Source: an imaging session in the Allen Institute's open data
# VIP cells at every depth rise when the screen goes blank, but running drives mainly the deeper ones

VIP interneurons are often described as one population with one job: they switch on when an animal is aroused and lift inhibition from the cortex around them. In the visual cortex of this mouse, the cells lying 140 to 310 µm deep did switch on with arousal. The VIP cells about 70 µm below the surface were different. While images were flashing, they responded only weakly to running or to a change of picture.

What united the depths was a response to the absence of a picture. Cells at every level became active when an image failed to appear, and stayed active for minutes once the images stopped. This needed no effort from the mouse, which gave up its task after about nine minutes. The circuit also produced something unexpected: rare bursts that swept up most of the VIP cells in an area, often while the eye was turned far to one side.

## The circuit and the experiment

VIP cells are inhibitory neurons named for the vasoactive intestinal peptide they make. Other work has shown that they inhibit somatostatin interneurons, which in turn inhibit the dendrites of excitatory cells. An active VIP cell can therefore release its excitatory neighbours. Somatostatin cells inhibit VIP cells in return, so the two groups compete. Only the VIP side of this competition was visible here.

The recording, from the Allen Institute, followed calcium signals about 11 times a second in a seven-month-old male mouse. It covered 74 cells in primary visual cortex (V1) and 62 in the neighbouring lateral visual area (LM), after five likely duplicates were set aside. Of these 136 cells, 45 were superficial (71–75 µm, probably in or at the border of layer 1), 45 were at middle depth (144–154 µm) and 46 were deep (215–308 µm, still within the upper layers). Activity is given as percentage fluorescence above baseline, ΔF/F, and differences as percentage points, with standard errors. Inferred firing means the size of detected calcium events, not counted spikes.

For an hour, one of eight photographs flashed for 250 ms every 750 ms, with grey in between. The mouse could earn water by licking when the picture changed. On 169 occasions a flash was omitted. Five minutes of grey screen came before and after the task, and a movie came last. These were not the pictures the mouse had trained on, but it had seen them in three earlier sessions.

The mouse caught 24 of 51 changes in the first ten minutes and just 1 of 287 afterwards. It kept alternating between rest and running, with running bouts filling 42% of the hour. Most of what follows therefore describes an awake animal that is no longer working for reward.

## Running recruits VIP cells according to depth

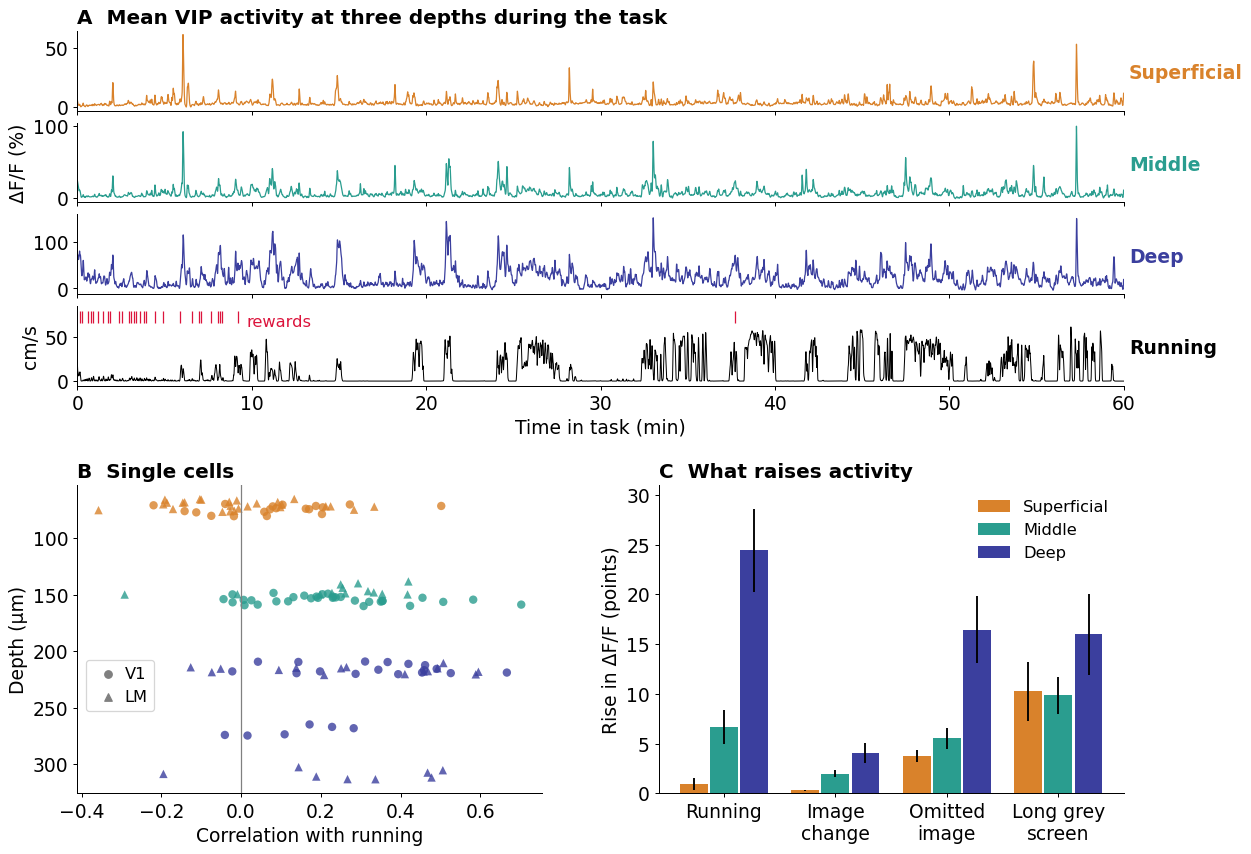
Running raised the mean activity of deep cells by 24 points, middle cells by 7 and superficial cells by only 1 (panel C). Strongly active cells lift these means, and the median cell rose by about 15, 3 and 0.2 points. The median correlation between a cell's activity and running was 0.29, 0.23 and 0.02 in the same order (panel B). Running significantly excited 74 of the 91 middle and deep cells, but only 18 of the 45 superficial ones. The superficial cells stood apart in both V1 and LM.

The deep cells seemed to report a state of arousal more than a speed. Their activity averaged 14% at rest, 45% at a slow 5–15 cm/s, and only 30% above 45 cm/s, though the fastest running came mostly in the second half-hour, when their running response had halved. Even in the motionless mouse, their mean activity followed pupil size, with a correlation of 0.55.

The superficial cells were not simply too faint to show a response. A long grey screen raised them by 10 points, as much as it raised the middle cells. Among cells with the clearest signals, the correlation with running was still 0.04 near the surface and 0.43 at depth. The gradient survived allowing for sideways brain movement and for background fluorescence. Each cell also kept its place in it: running correlations in the two halves of the hour agreed at 0.89.

Fifteen cells dimmed significantly during running, and 12 of them were superficial, but this need not mean that they fired less. The dimming was only about 2 points, and as a group the 12 produced no fewer large calcium transients. A slight vertical shift of the brain could account for it, as could light from the deeper cells that lay under five of them. Nor were superficial cells wholly indifferent to running. Across all 45, transients doubled in rate, against a roughly threefold rise in deep cells. On the grey screen before the task, which included only 35 seconds of running, they followed it almost as well as the other cells (0.19).

One possible explanation for the gradient is a difference in cell type. Bugeon and colleagues (2022) found that most VIP cells in V1 are more active during running, but that a Reelin-expressing type thought to lie in layer 1 does the opposite. Acetylcholine from the basal forebrain excites VIP cells (Alitto and Dan, 2013), and different receptors for it could produce such a split. The molecular identity of the cells here is unknown, and the superficial ones might instead receive different inputs while pictures are showing. Whatever its cause, the division extended to LM.

## By their fourth session, the pictures mostly suppress the cells

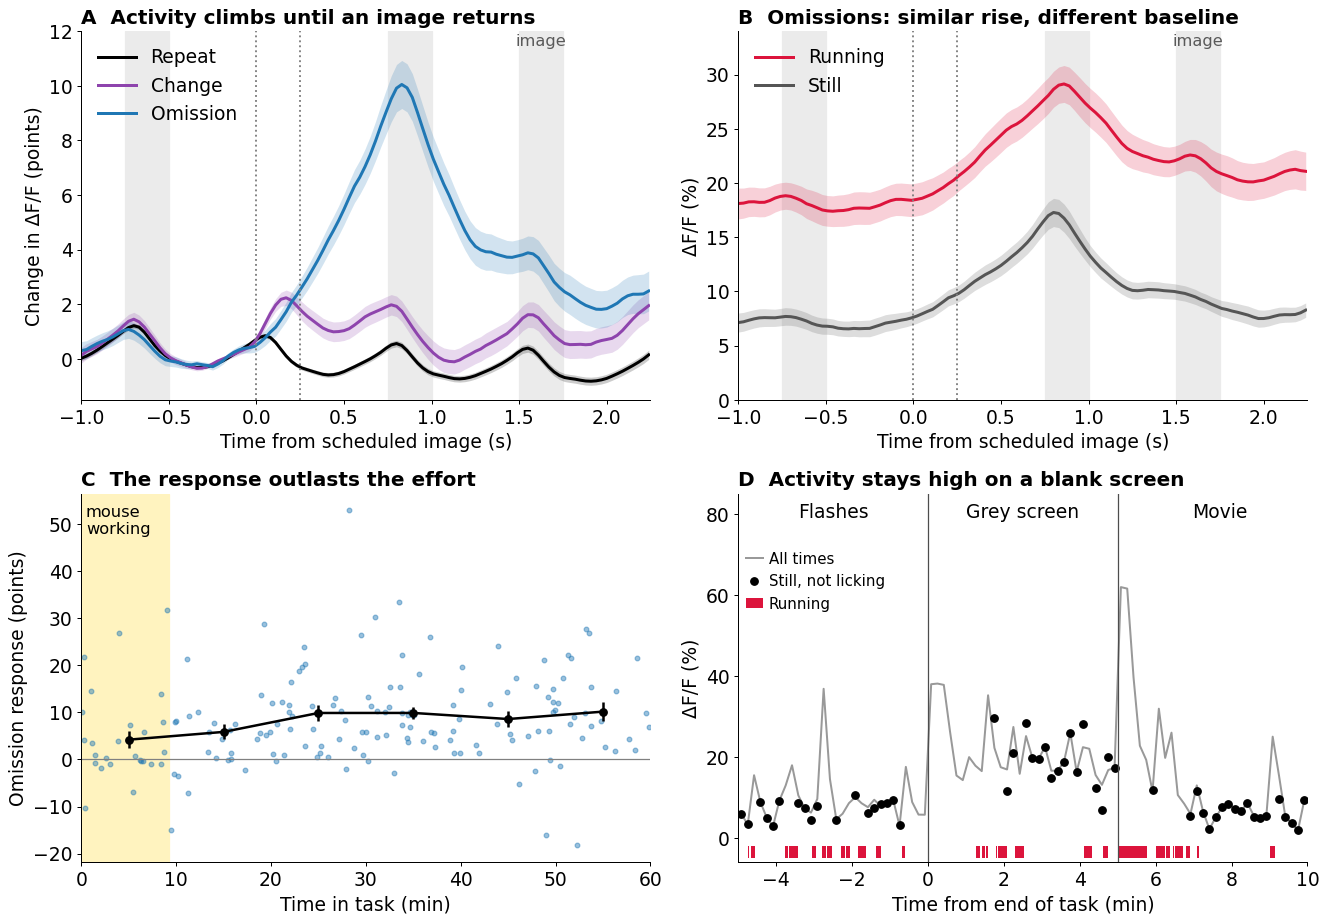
Garrett and colleagues (2020) showed that novel images drive VIP cells, whereas familiar images suppress them and leave them to ramp up between flashes. After only three earlier sessions with these pictures, this circuit was already largely in the familiar mode (panel A). Of 101 cells that followed the flash rhythm, 75 peaked around the moment an image appeared, having climbed through the preceding grey. Each repeated image then halved the population's inferred firing.

LM showed this pattern more uniformly than V1. It held in 47 of 62 LM cells but only 28 of 74 V1 cells. Another 19 V1 cells, and 7 in LM, peaked later in the cycle, as cells excited by the picture would.

A change of picture briefly overcame the suppression. It excited 51 cells, with a peak about 0.2 seconds after onset, even though the mouse ignored most changes. Like running, a change reached mainly the lower cells: 43 of 91, against 8 of 45 superficial cells. The mean response was 0.3 points near the surface, 2.0 in the middle and 4.1 at depth. A plausible source is the local excitatory cells, which would respond more strongly to a fresh picture than to one they have adapted to.

## The response to a missing image needs neither effort nor running

When a flash was omitted, the climb continued. Inferred firing reached about three times its usual pre-image level, and fluorescence peaked at 0.83 seconds, just after the next picture arrived. Omissions excited 103 of the 136 cells and suppressed none. The responders included 31 of the 45 superficial cells, and 11 of the 15 cells that dimmed with running. The mean rise was 8.6 ± 0.7 points, four times the response to a change. It grew from under 4 points near the surface to 16 at depth, and was larger in LM (10.5) than in V1 (7.1). Running speed, pupil size and brain position showed no matching change.

Running lifted the activity before an omission from 7% to 19%, yet left the rise itself about the same (panel B). The rise was 9.3 ± 1.0 points at rest and 9.0 ± 1.2 during running. Both responses were largest in deep cells, but at any one depth, how closely a cell followed running said little about its omission response (rank correlations below 0.1). During the task, the two influences behaved like separate inputs that add.

The omission response did not fade when the mouse gave up. It averaged about 5 points over the first 20 minutes and about 10 over the remaining 40 (panel C). The increase came some ten minutes after the mouse stopped working, so it may reflect time or accumulated exposure more than disengagement. Either way, an eager wait for reward is not what sustained it.

## The cells stay active long after any image is due

An omission response could signal a broken prediction. It could also be what VIP cells do whenever pictures stop holding them down. The end of the task helps to tell these apart, because the flashes ceased and the screen stayed grey for five minutes (panel D).

With the mouse still and not licking, and its pupil about the same size, mean activity rose from 8% late in the task to 20% on the grey screen. It rose in 128 of the 136 cells. In the last two minutes, long after a flash could reasonably be expected, it was still 18%. Cells with larger omission responses tended to rise more on the grey screen, though the relation was modest (rank correlation 0.31).

The grey screen before the task also kept the resting cells active, at 12% or more against 6% during the early flashes. The later grey screen may have added a rebound from an hour of pictures, but the pupil was also larger by then, and the baseline at the start of the recording is uncertain.

The simplest reading is that an omission shows the first second of a release from suppression. Strong images probably recruit somatostatin cells, which hold VIP cells down until the screen goes blank. That would fit the opposite contrast preferences of the two cell types (Millman and colleagues, 2020). It would also fit electrical recordings in this task, in which visual cortical neurons ramp straight through the time of the missing image (Nitzan and Buzsáki, 2025). An additional prediction signal during omissions remains possible.

Two observations complicate this account. On the later grey screen, running added nothing to the already high activity, so the two influences do not always add. And pictures did not always suppress the cells. As the movie began, the mouse ran hard and mean activity surged to 62% for 20 seconds. Deep cells averaged 120%, more than in any equally long stretch of the task, and middle cells 55%, while superficial cells stayed at 11%. A fresh scene and high arousal probably acted together. Only once the mouse had settled did activity during the movie fall back to 7%.

## Running makes the picture easier to read from VIP cells

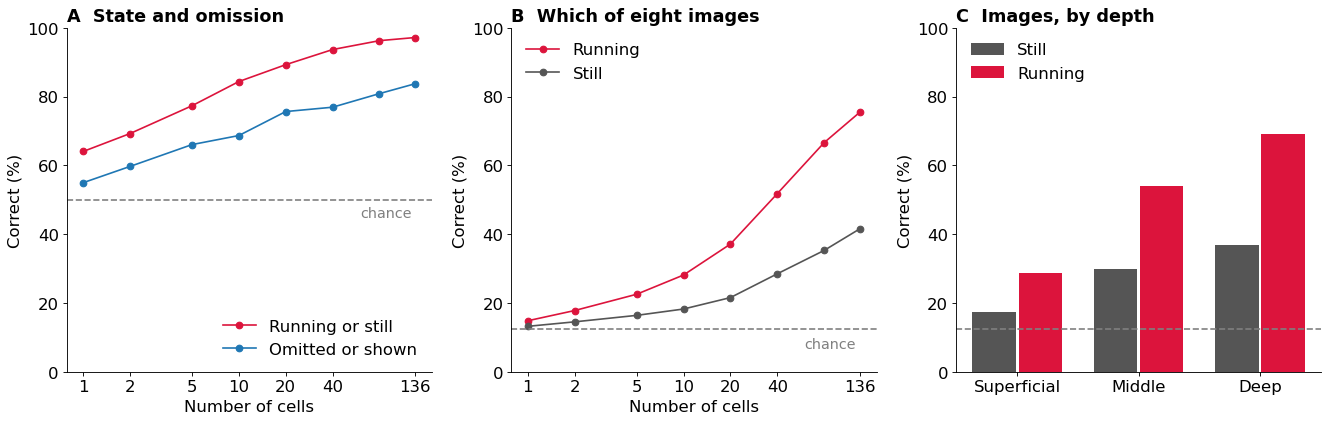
A few cells were enough to reveal the animal's state. On stretches of the session held out for testing, one randomly chosen cell distinguished running from rest 64% of the time, ten cells 84% and all 136 cells 97%, where chance is 50%. Even the superficial cells together reached 88%, though the tissue around them gave 75%, so part of their signal may be optical. A single omission was harder to detect, at 69% with ten cells and 84% with all of them.

Individual cells said little about which picture was showing. Although about half had a significant preference, picture identity explained only 1.4% of the median cell's variation from flash to flash. Together, however, the cells identified the picture on 56% of flashes, where chance is 12.5%. This pattern built up as a picture repeated. Accuracy was only about 25% on the first flash after a change and reached about 50% by the third.

That ability depended strongly on state. The population was right 42% of the time at rest and 76% during running (panel B). Forty cells in the running mouse, at 52%, did better than all 136 in the resting one. Accuracy was still rising at the full population size. Depth mattered here too: during running, similarly sized groups of superficial, middle and deep cells scored 29%, 54% and 69% (panel C). Eye position, pupil size and speed together scored only about 20% during running, so these movements do not explain the result.

The deeper VIP cells therefore carry a slow pattern specific to the scene as well as a general arousal signal. Probably arousal brings them close enough to threshold for weakly selective local inputs to show in their firing. Some of the gain may also arise because calcium imaging detects vigorous firing more easily than sparse firing.

## Rare bursts sweep through a whole area

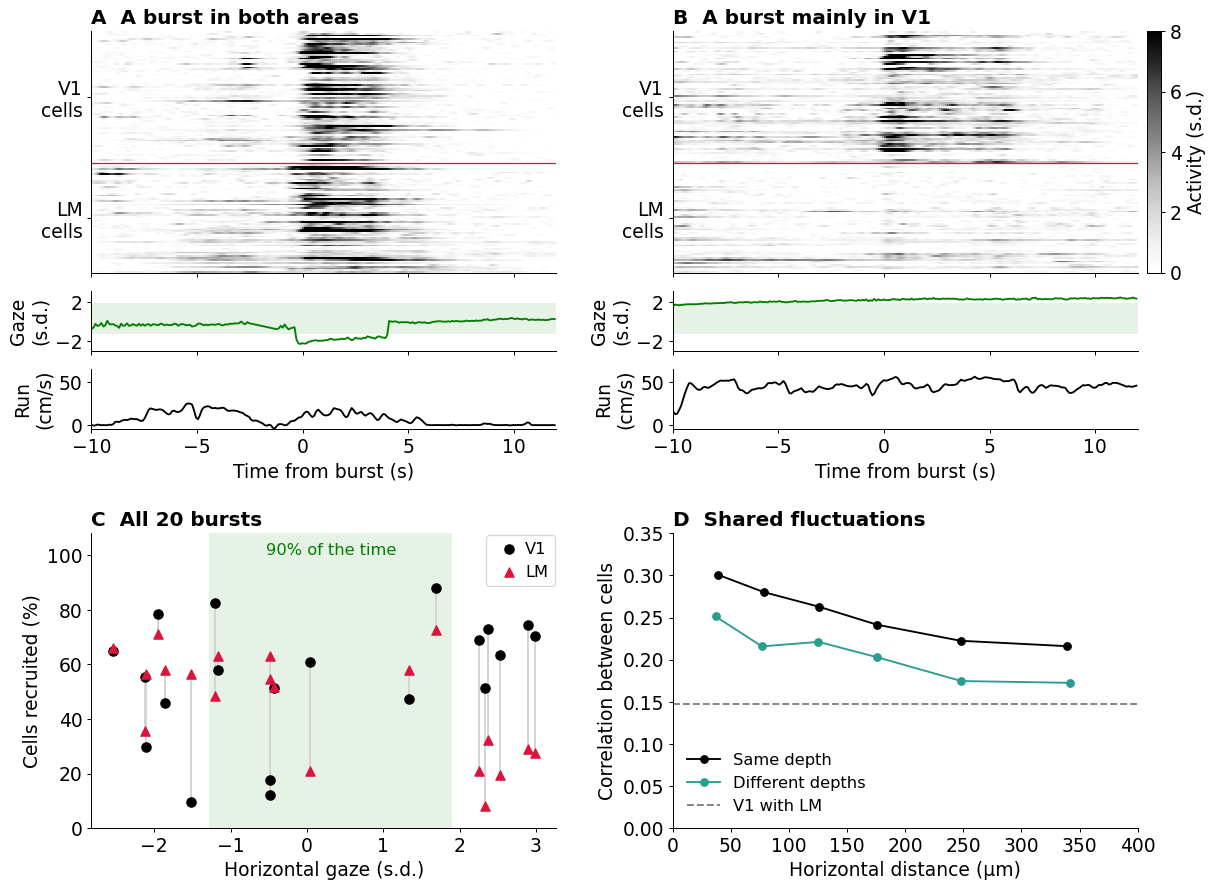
Large calcium transients were sparse. The median cell produced one a minute, about 0.7 seconds wide and 60 points high. The rate rose with depth, from 0.5 to 1.1 to 1.7 a minute, and the busiest fifth of the cells produced 55% of all transients.

Against this quiet background came 20 bursts, in which more than half of an area's cells were simultaneously within their own top 5% of activity. Cells shifted independently in time never exceeded 23%. These were the largest of a continuous range of shared events, nearly 60 of which recruited more than 40% of an area's cells. The bursts lasted a median of 1.2 seconds, and the largest recruited 88% of the V1 cells. They filled 1% of the hour but held 19% of the median cell's inferred firing. Superficial cells took part as well. Five bursts passed the halfway mark in both areas, nine only in V1 and six only in LM (panels A and B).

Seventeen bursts fell within running bouts, but most running produced none. The more surprising link was with the eye. Twelve of the 20 peaked while horizontal gaze was in the outermost tenth of its distribution, where about three would be expected at matched running state and pupil size (panel C). Counting only bursts more than 30 seconds apart left 8 of 15, against two expected. The side mattered too. The six bursts at one extreme of gaze, which came from just three episodes, recruited on average 67% of V1 cells and only 23% of LM cells. Five of the 20 bursts began within half a second of a picture change, where one would be expected.

The bursts did not look like optical artefacts. The brain moved sideways no more than in ordinary running, the eye was open, and cell bodies brightened about six times as much as the tissue around them.

One guess is that an unusual gaze places a blank or low-contrast part of the scene over the patch of visual field that an area's cells serve. That would remove visual suppression just when arousal is high, and could do so in one area and spare the other. Extreme gaze might instead mark a kind of alertness that the pupil misses. The link was noticed after the fact and rests on few events, so it needs testing in other animals.

## Shared fluctuations are broad, with a local component

Pictures, running and pupil size accounted for little of what the cells had in common. Allowing for them reduced the mean correlation between cells in one area only from 0.24 to 0.21. Leaving out the bursts and the seconds around them reduced it much further, to 0.13.

Over the whole hour, bursts included, the correlation fell gently with distance (panel D). Cells at the same depth correlated at 0.30 when 20–50 µm apart and 0.22 when more than 300 µm apart. Cells at different depths showed a similar decline, from 0.25 to 0.17, which argues against light spilling between neighbours as the cause. Even V1 and LM cells correlated at 0.15. Superficial and deep cells in one area, at 0.16, were hardly more alike than cells in different areas, whereas pairs within either group reached 0.22–0.23. Without the bursts, the decline at one depth remained, from 0.20 to 0.11, and the correlation between areas halved to 0.08.

This pattern suggests a widespread input shared by both areas, with local inputs layered on top that differ by position and depth. If VIP cells release their excitatory neighbours as they do in other experiments, this circuit has at least two ways of doing so. A blank scene engages VIP cells at all the depths recorded. Arousal during vision engages mainly the deeper ones, and those are the cells that also carry the most information about what the mouse is seeing.

